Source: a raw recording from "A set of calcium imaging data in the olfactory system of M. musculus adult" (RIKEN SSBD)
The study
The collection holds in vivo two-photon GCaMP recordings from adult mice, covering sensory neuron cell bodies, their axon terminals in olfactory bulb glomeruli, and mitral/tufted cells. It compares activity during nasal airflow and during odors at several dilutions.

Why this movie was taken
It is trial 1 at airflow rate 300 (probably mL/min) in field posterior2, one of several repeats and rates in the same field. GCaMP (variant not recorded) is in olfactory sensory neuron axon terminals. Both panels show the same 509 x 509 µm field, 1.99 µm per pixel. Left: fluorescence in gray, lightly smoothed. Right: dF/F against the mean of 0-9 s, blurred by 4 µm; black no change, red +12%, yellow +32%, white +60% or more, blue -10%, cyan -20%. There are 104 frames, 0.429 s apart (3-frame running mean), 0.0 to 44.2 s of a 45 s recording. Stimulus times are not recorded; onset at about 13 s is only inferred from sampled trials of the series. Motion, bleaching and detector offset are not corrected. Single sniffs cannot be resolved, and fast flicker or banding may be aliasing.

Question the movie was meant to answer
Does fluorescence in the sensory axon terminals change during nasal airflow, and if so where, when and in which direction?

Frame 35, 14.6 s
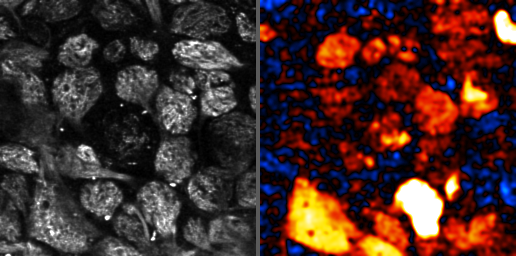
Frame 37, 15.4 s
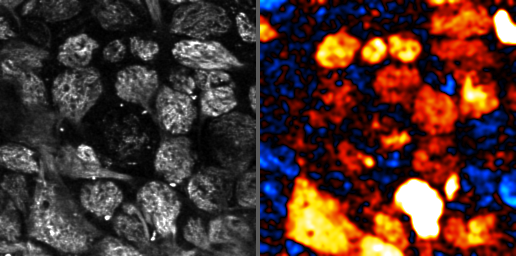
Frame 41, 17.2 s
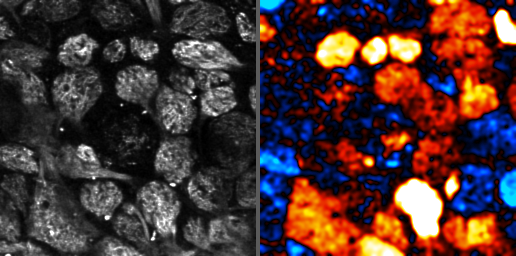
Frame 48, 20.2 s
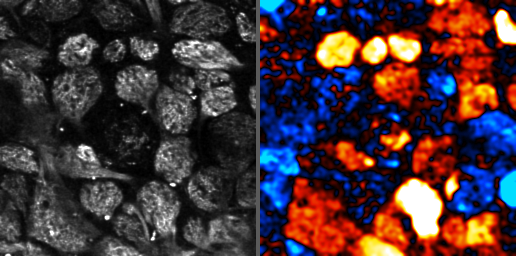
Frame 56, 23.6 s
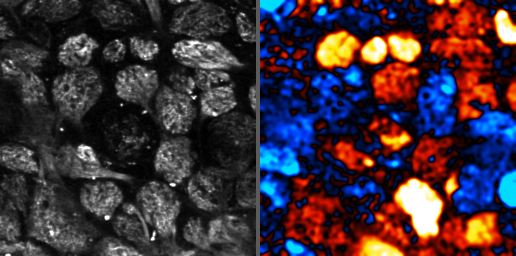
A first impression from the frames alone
Glomerulus-confined falls during airflow, reaching nearly 30% and reversing. These outlines go negative from about 14-17 s while adjacent glomeruli rise and gaps stay nearly flat. The right-edge one reaches about -27% in raw fluorescence, then recovers over about 10 s. A fall this large implies substantial resting calcium or indicator fluorescence that airflow can remove. Less ongoing or breathing-driven axon firing, or GABA/dopamine inhibition, could do this. Sensory axon suppression by plain airflow is less expected than excitation.

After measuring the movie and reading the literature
Airflow dims some smell-nerve terminals, brightens their neighbours
When air was blown through a mouse's nose, the nerve endings in nine of nine selected spots in one field of the brain's smell centre dimmed in all six recordings while neighbours brightened, which suggests, without proving it, that these endings were active at rest and became quieter.

Olfactory sensory neurons of one receptor type send their axons to common glomeruli, so a glomerulus-shaped change in presynaptic GCaMP usually reports one input type. Here nasal airflow brightens many glomeruli, one by about 160%. The first reader noticed that others darken. They do.

The cause could not be tested: these files have no reference channel, depth stack, soma recording, drug or breathing trace. What is seen is the fall itself. Nine patches chosen in the main movie all fall beyond same-size sham windows, and in the five other movies of this field they do so in 45 of 45 cases. All six movies probably come from one animal. The right-edge glomerulus loses 44% of its displayed brightness at 19-24 s, the lower left-edge one 21% and the small one below the spindle 20%. The display removes a pedestal of about 30 units; restoring it gives -27% for the right edge, exactly the reader's figure. The true size lies between. Neither the three-frame averaging nor the display can make a ten-second fall with this sign.

An optical cause is unlikely but not excluded. The image moves at most 0.3 pixel, and the right-edge change stops at its outline. Against this, fine texture changes slightly during flow even in three glomeruli that barely change brightness, and it does not scale exactly with brightness in the right-edge and right-upper patches.

The interpretation is half supported. A fall this large does need resting signal that can be removed, and receptor-dependent spontaneous firing is known. The lower left-edge glomerulus suggests a variable resting level: when it starts dim, in both low-rate movies, it overshoots by 48% after flow ends; when it starts bright, in all four movies at rate 300, it only returns. Rate and starting level are confounded, so this is not shown to depend on flow.

Where the fall arises is open. The right-edge fall lags the fastest excitation by 0.4-1.4 s, which fits lateral presynaptic inhibition but equally slow indicator decay; one paper states that GABA-B reduction is largely intraglomerular. Reduced basal receptor activity, trace odours in the line, and loss of breathing-driven input remain.

The nearest paper opened, PMC7335155, reports inhibitory sensory-neuron responses to odours. What is left as new is the airflow stimulus and one glomerulus's overshoot. The likely source, Iwata and colleagues 2017, was not available and may show this. I judge it a repeatable new case of a known kind, of moderate interest.

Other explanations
1. Axial motion or defocus as the main cause. For: several of the largest falls lie at the image border; no z-stack; texture correlation falls to 0.945-0.98 even in three little-changing glomeruli. Against: drift <=0.3 px, correlation 0.87-0.99 in the falling patches, sharp outlines, same sign in 54 of 54. About 5%.
2. Blood-volume absorption or indicator pH. For: slow course; one dark area falls 8-22% relative. Against: cut-off at outlines, opposite sign next door, overshoot of the lower-left glomerulus. About 6% together.
3. Display, averaging or projection. The 3-frame mean spans 1.3 s and cannot make a 10 s fall; no projection over depth is recorded; the fall is in the gray panel as well as in dF/F. Black-point subtraction inflates the size (-27% to -44%) but not the sign. Below 1%.
4. Lateral presynaptic inhibition (GABA-B or dopamine). For: right-edge fall lags the fastest excitation by about 0.4-1.4 s. Against: slow indicator decay gives the same lag, and PMC7335155 states that GABA-B reduction is largely intraglomerular. About 30% of the calcium case; untested.
5. Inhibition at the receptor by trace odours. Untested; contained in the 50% epithelial share.
6. Loss of breathing-driven drive when steady flow begins. Untested; no breathing trace and 2.3 Hz sampling.

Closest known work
NEAREST OPENED: PMC7335155 (passages): OSN terminals and somata imaged in freely breathing mice; says inhibitory responses are more easily detected in glomeruli than in somata and cites GABA-B suppression of presynaptic calcium. Same: inhibitory OSN signals in glomeruli. Differs: odours. What is left as new: repeatable falls during a stimulus labelled airflow only, and the offset overshoot of one glomerulus.
Inagaki, Iwata, Iwamoto & Imai 2020, 'Widespread inhibition, antagonism, and synergy in mouse olfactory sensory neurons in vivo' (no PMC id; NOT opened, title only, from reference lists): probably the nearest overall; lead only.
PMC12506969 (passages): airflow sensing by the mouse olfactory system; cites OSN mechanosensitivity. Differs: bulb inhibitory network and behaviour; no OSN-terminal falls in passages seen.
PMC6597857 (passages): clean-air inhalation suppresses some bulb output cells (21 of 231 superficial tufted, 2 of 89 mitral). Differs: postsynaptic.
PMC7873094 (passages): spontaneous OSN firing depends on receptor type, the resting activity a fall needs.
PMC9352350 and PMC7073388 (passages): OSN glomerular maps; no matching falls in passages seen; the latter set negative values to zero in its maps.
PMC6596515 and PMC4299258: not openable.

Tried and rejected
Lateral drift, sham windows, edge profile, onset timing, black-point calibration, per-movie counts with same-size shams and texture in unchanged glomeruli. Automatic onsets failed for weak patches (for example 5.07 s for right-lower), so only strong ones are used. The earlier idea that texture simply scales with brightness was dropped: it fails for right-upper and the right edge. A fall graded by flow rate is not claimed: resting brightness changes between movies, one movie each at 100 and 50, and LeftUp goes the opposite way to top-left. Patches were selected on the main movie, so its own count is not independent; the other five movies are the test (45 of 45). Searches found no direct match; the last two were refused.

